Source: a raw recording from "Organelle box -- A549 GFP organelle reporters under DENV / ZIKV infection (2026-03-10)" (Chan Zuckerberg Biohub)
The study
Live human lung adenocarcinoma cells (A549), each well carrying one GFP-tagged organelle marker, were imaged every 6 h on a spinning-disk confocal in two uninfected wells, a dengue-virus well and a Zika-virus well. The virus dose is not given.

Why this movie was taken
It is one uninfected control field (well B5) in a collection made to follow organelle markers with and without infection; 29 control, 16 dengue and 16 Zika fields have this marker. Fields of one well may overlap and are not independent replicates. Left panel: GFP-tagged G3BP1, listed as a stress granule marker, as a maximum projection that may not span the whole cell depth. Right panel: label-free phase of the same field, one plane, reconstructed from brightfield. There are only 4 frames, at 0, 6, 12 and 18 h after the first, so cells can move, divide or detach unseen between them. Scale 0.353 µm per pixel. Fluorescence is shown with gamma 0.7 and fixed contrast, and the brightest parts can saturate; bleaching, drift and focus are not corrected. The field was not chosen for what it shows and may be uneventful.

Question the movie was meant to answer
Without virus, how is G3BP1 distributed in the cells, and do its distribution, the cells' shape or their number change over 18 h?

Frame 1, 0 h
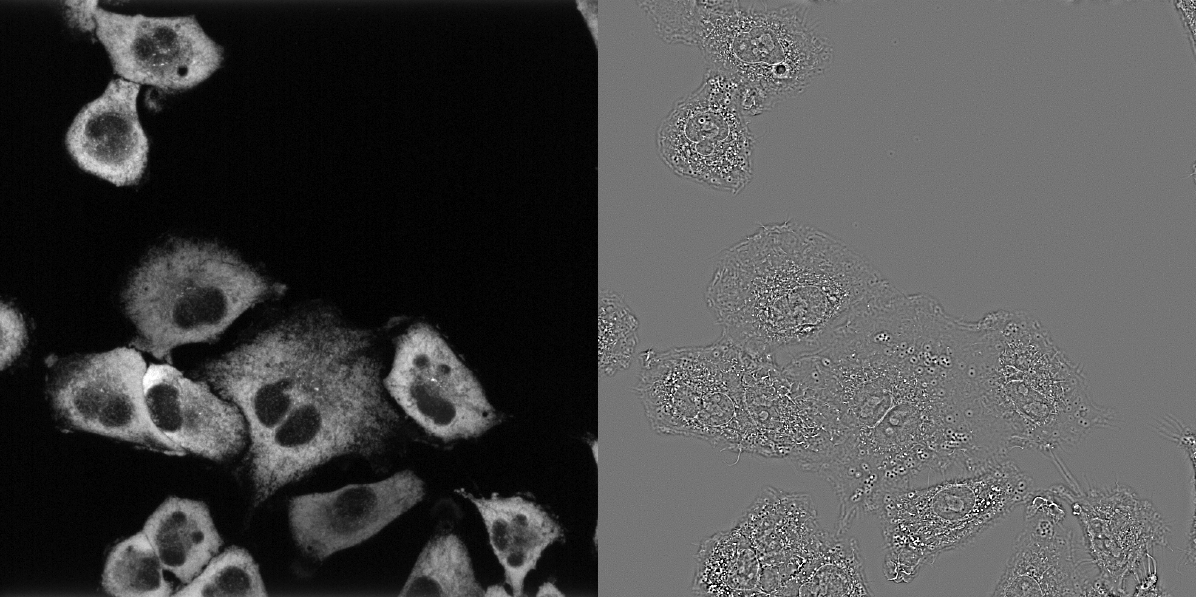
These A549 lung carcinoma cells carry GFP-tagged G3BP1, an RNA-binding protein that normally stays dispersed in the cytosol. From other work, when stress blocks translation initiation, often through eIF2α phosphorylation, mRNAs run off their ribosomes and G3BP1 crosslinks them into stress granules within tens of minutes. Flaviviruses such as dengue and Zika can interfere with this assembly [PMC6613768], so uninfected cells are needed to show how G3BP1 behaves at rest over 18 h.

Here the cells look unstressed. G3BP1 fills the cytoplasm as a fine-grained haze and is largely kept out of the nuclei, which stand out as dark ovals. A few cells have tiny specks near the nucleus, far fewer than a typical stress-granule response; they could be small G3BP1 assemblies or autofluorescent lysosomes. One round G3BP1-free spot, in the upper island, has a sharp rim in phase and is probably a vacuole or lipid droplet. Others, such as two about 4 µm wide in the cell at the island edge beside the broadest cell, lack such a rim and are as likely to be micronuclei. Several other nuclei look lobed, which suits a chromosomally unstable tumour line.

The cells sit in loose islands with open substrate around them, flattened and adherent in phase. One very broad cell appears to hold two nuclei in a shared cytoplasm, probably after failed cytokinesis or just before daughters separate. Signal differs between neighbours, reflecting expression, cell thickness or both, and it fades toward thin margins. No cell is clearly in mitosis.

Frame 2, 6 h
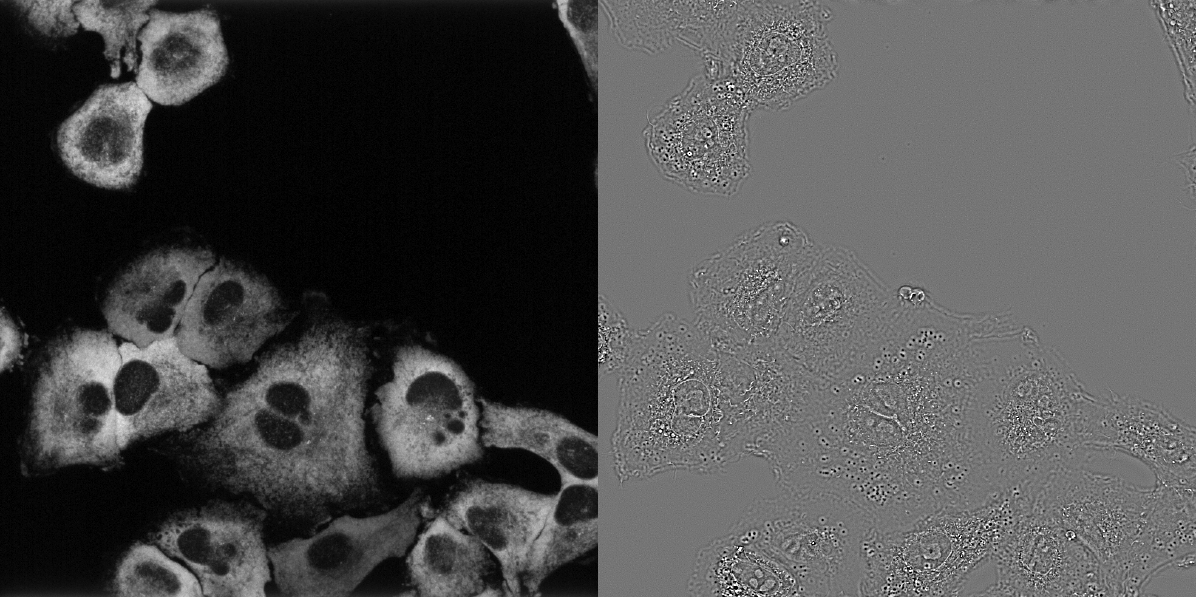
The cells keep growing and rearranging while G3BP1 stays dispersed, so nothing here suggests a sustained stress response. Where one large cell lay next to the binucleate cell, two now sit side by side with similar, moderate G3BP1 signal, separated by a narrow cleft and together covering about the same ground. The mother probably divided and its daughters respread between frames, though mitosis itself was missed. One daughter's nucleus looks split in G3BP1, but phase suggests a single oval outline around it, so cytoplasm folded over or indenting the nucleus is as likely as a chromosome-segregation error.

The broad cell still holds two closely paired nuclei in one continuous cytoplasm six hours later. That favours stable binucleation over my earlier alternative of daughters about to separate. Its margins have shifted, and more cells occupy the ground beyond it, probably by migration as well as division, which fits active crawling and adhesion.

The neighbouring cell at the island edge again has several small, round G3BP1-free bodies beside its main nucleus. Their signal is about as low as the nucleus itself and they lack the rim of a vacuole, so micronuclei from an earlier faulty division are the better guess.

The perinuclear specks remain sparse, including a small cluster in that same cell. A brief stress-granule episode between frames cannot be excluded, because granules can form and dissolve within hours.

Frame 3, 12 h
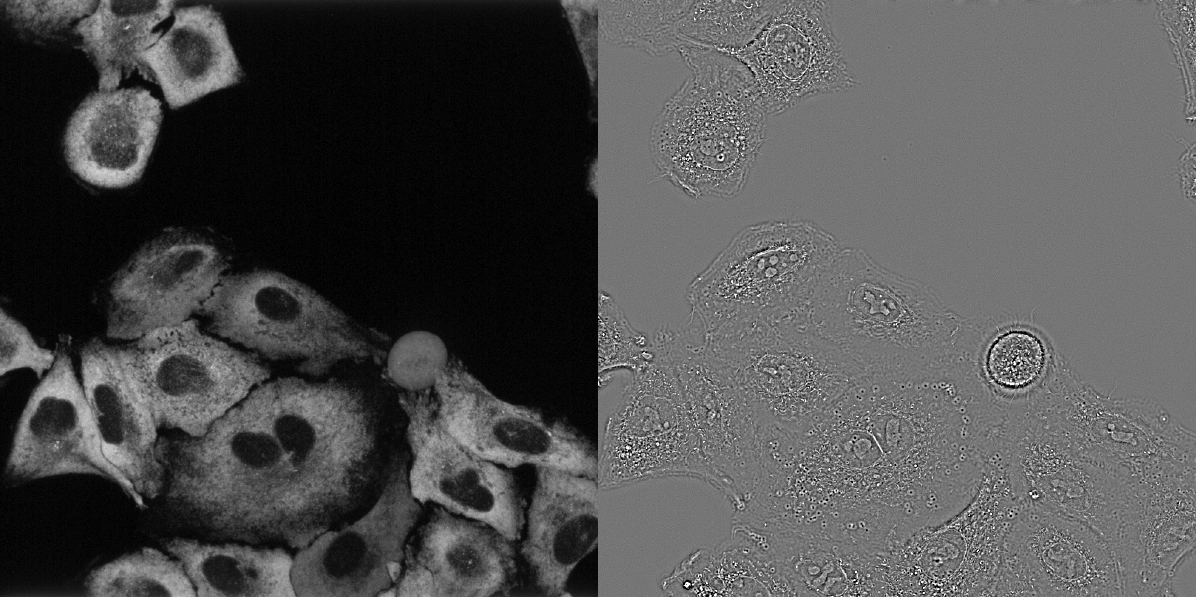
One cell has rounded up at the edge of the island, just beyond the binucleate cell, and is probably in mitosis, most likely near metaphase. G3BP1 now fills a sphere about 21 µm wide with no dark interphase nucleus, as expected once the nuclear envelope breaks down and cytosolic protein mixes in. The fill is not quite even: a faint central band, roughly 15% dimmer at its core and about 10 µm long, lies where condensed chromosomes lined up on the spindle would exclude the protein. Fine fibres still radiate from the cell in phase, resembling the retraction fibres that anchor mitotic cells. Early death or detachment is less likely, because the outline is smooth and unblebbed, though chromosomes are unlabelled. The neighbour that carried small G3BP1-free bodies at 6 h is no longer seen as a spread cell and lay next to this spot, so it is the best candidate parent.

On the other side of the binucleate cell, three cells now stand where two stood, so one probably divided, although migration could also explain it. The pair of likely daughters is moving apart, and one has elongated toward the rounded cell. The sister whose nucleus looked split now has a single oval one, which weakens the idea that its chromosomes were badly shared.

The binucleate cell keeps both nuclei in one cytoplasm through a third time point, strengthening the case for stable binucleation. G3BP1 remains dispersed with only rare specks, so growth and crowding have not brought visible stress granules.

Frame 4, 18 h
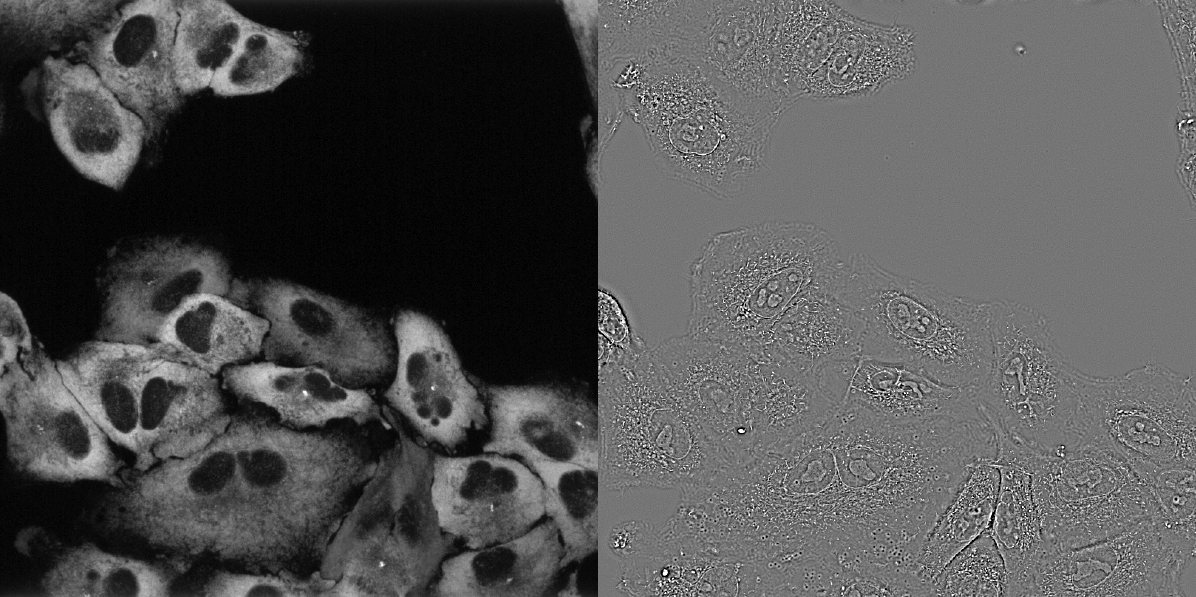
The island keeps proliferating, and some divisions probably distribute chromosomes poorly. The rounded cell is gone, and two spread cells with similar, strong G3BP1 signal now lie nearby: one about 10 µm from its former site, the other some 43 µm away, wedged beside the binucleate cell. They are probably its daughters, which supports mitosis over death. The link to the first is stronger; migration could have brought either, and equal signal proves little because other neighbours are as strong. Both have several separate rounded G3BP1-free areas, probably lobed nuclei and micronuclei from missegregation, although vacuoles could account for the smallest. In other cells, chromosomes caught in micronuclei often missegregate again at the next division [PMC6505630].

Further divisions are likely. In the upper island, two cells with lobed nuclei sit where one stood. The weakly labelled cell beside the binucleate one has given way to at least two equally weak cells pressed together, with thick borders in phase as if not fully respread, probably its daughters. Another strongly labelled cell with a notched nucleus has appeared among the cells on the opposite flank, by division or migration. The binucleate cell itself still shows no separation.

Bright specks near some nuclei are now more conspicuous, the brightest standing two to three times above the surrounding signal, but number only about one or two per cell. They could be small G3BP1 assemblies, aggregates or autofluorescent lysosomes. Most G3BP1 remains dispersed, so no widespread stress-granule response is visible at any of the four time points.

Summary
These A549 cells keep G3BP1 dispersed in the cytosol while they crawl, spread and proliferate. From other work, blocked translation initiation frees mRNA, which G3BP1 crosslinks into stress granules. No such widespread condensation appears here. At 0 h, flat cells in loose islands hold G3BP1 as a fine haze outside their nuclei, some of which are lobed or accompanied by probable micronuclei. By 6 h, two similar cells stand where one large cell lay, probably daughters. At 12 h, one cell is round and anchored by fine fibres; G3BP1 fills it except for a faint central band where aligned chromosomes would lie, which is probably mitosis near metaphase. By 18 h it has gone, and two strongly labelled cells lie nearby, probably its progeny. Two cells also replace one in the upper island, and a weakly labelled cell has probably divided too. A broad binucleate cell persists throughout without dividing into two. Sparse perinuclear specks become more conspicuous by 18 h, but most G3BP1 stays diffuse.

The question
The movie answers the question largely for this field. In all four frames G3BP1 is mainly diffuse, cytoplasmic and excluded from nuclei, with differing signal between neighbours. Its overall distribution is stable, apart from the round cell at 12 h and the brighter specks at 18 h. Bright specks stay few: about 10 in the field at 18 h, close to the 12 to 13 in two other uninfected fields. One dengue and one Zika field with the same marker and display reach about 100, with many puncta per affected cell, so condensed G3BP1 would have been seen here; those puncta are not proven stress granules. Cells change shape repeatedly, and 12 to 18 h best shows rounding and probable respreading. Cells in view rise from roughly 14 to 22, and labelled cells cover about 25% of the field at 0 h and 43% at 18 h, probably through division, migration and spreading; edge crossings prevent a proliferation rate. Other uninfected fields fill in similarly. Six-hour gaps could hide brief granules, and a few fields cannot establish how all uninfected cells behave.

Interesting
1. Nuclear defects may pass through division. Beside the binucleate cell, a cell with small extra G3BP1-free areas at 0 and 6 h is the best candidate parent of the round cell at 12 h; the likely daughters at 18 h have several such areas. This could mean recurrent missegregation, as micronucleated cells show elsewhere [PMC6505630]. Confidence is moderate at best, since lineage was not tracked and vacuoles also exclude G3BP1, although the areas in the candidate parent lack a vacuole's phase rim. Test with labelled histone H2B, a lamin marker and imaging every 5 minutes.

2. The binucleate cell keeps two nuclei for 18 h, suggesting earlier cytokinesis failure or cell fusion. Persistence is fairly certain; origin and cell-cycle arrest are not. Test with a membrane dye, a FUCCI cell-cycle reporter and longer tracking.

3. Conspicuous specks, about one or two per affected cell, at 18 h could be G3BP1 aggregates, small granules or autofluorescent lysosomes. Similar specks in other uninfected fields make them part of the resting background rather than a local stress response. Confidence in their identity is low. Test by imaging untagged cells, staining for TIA1, poly(A) RNA and LAMP1, and adding cycloheximide, which should dissolve true stress granules.

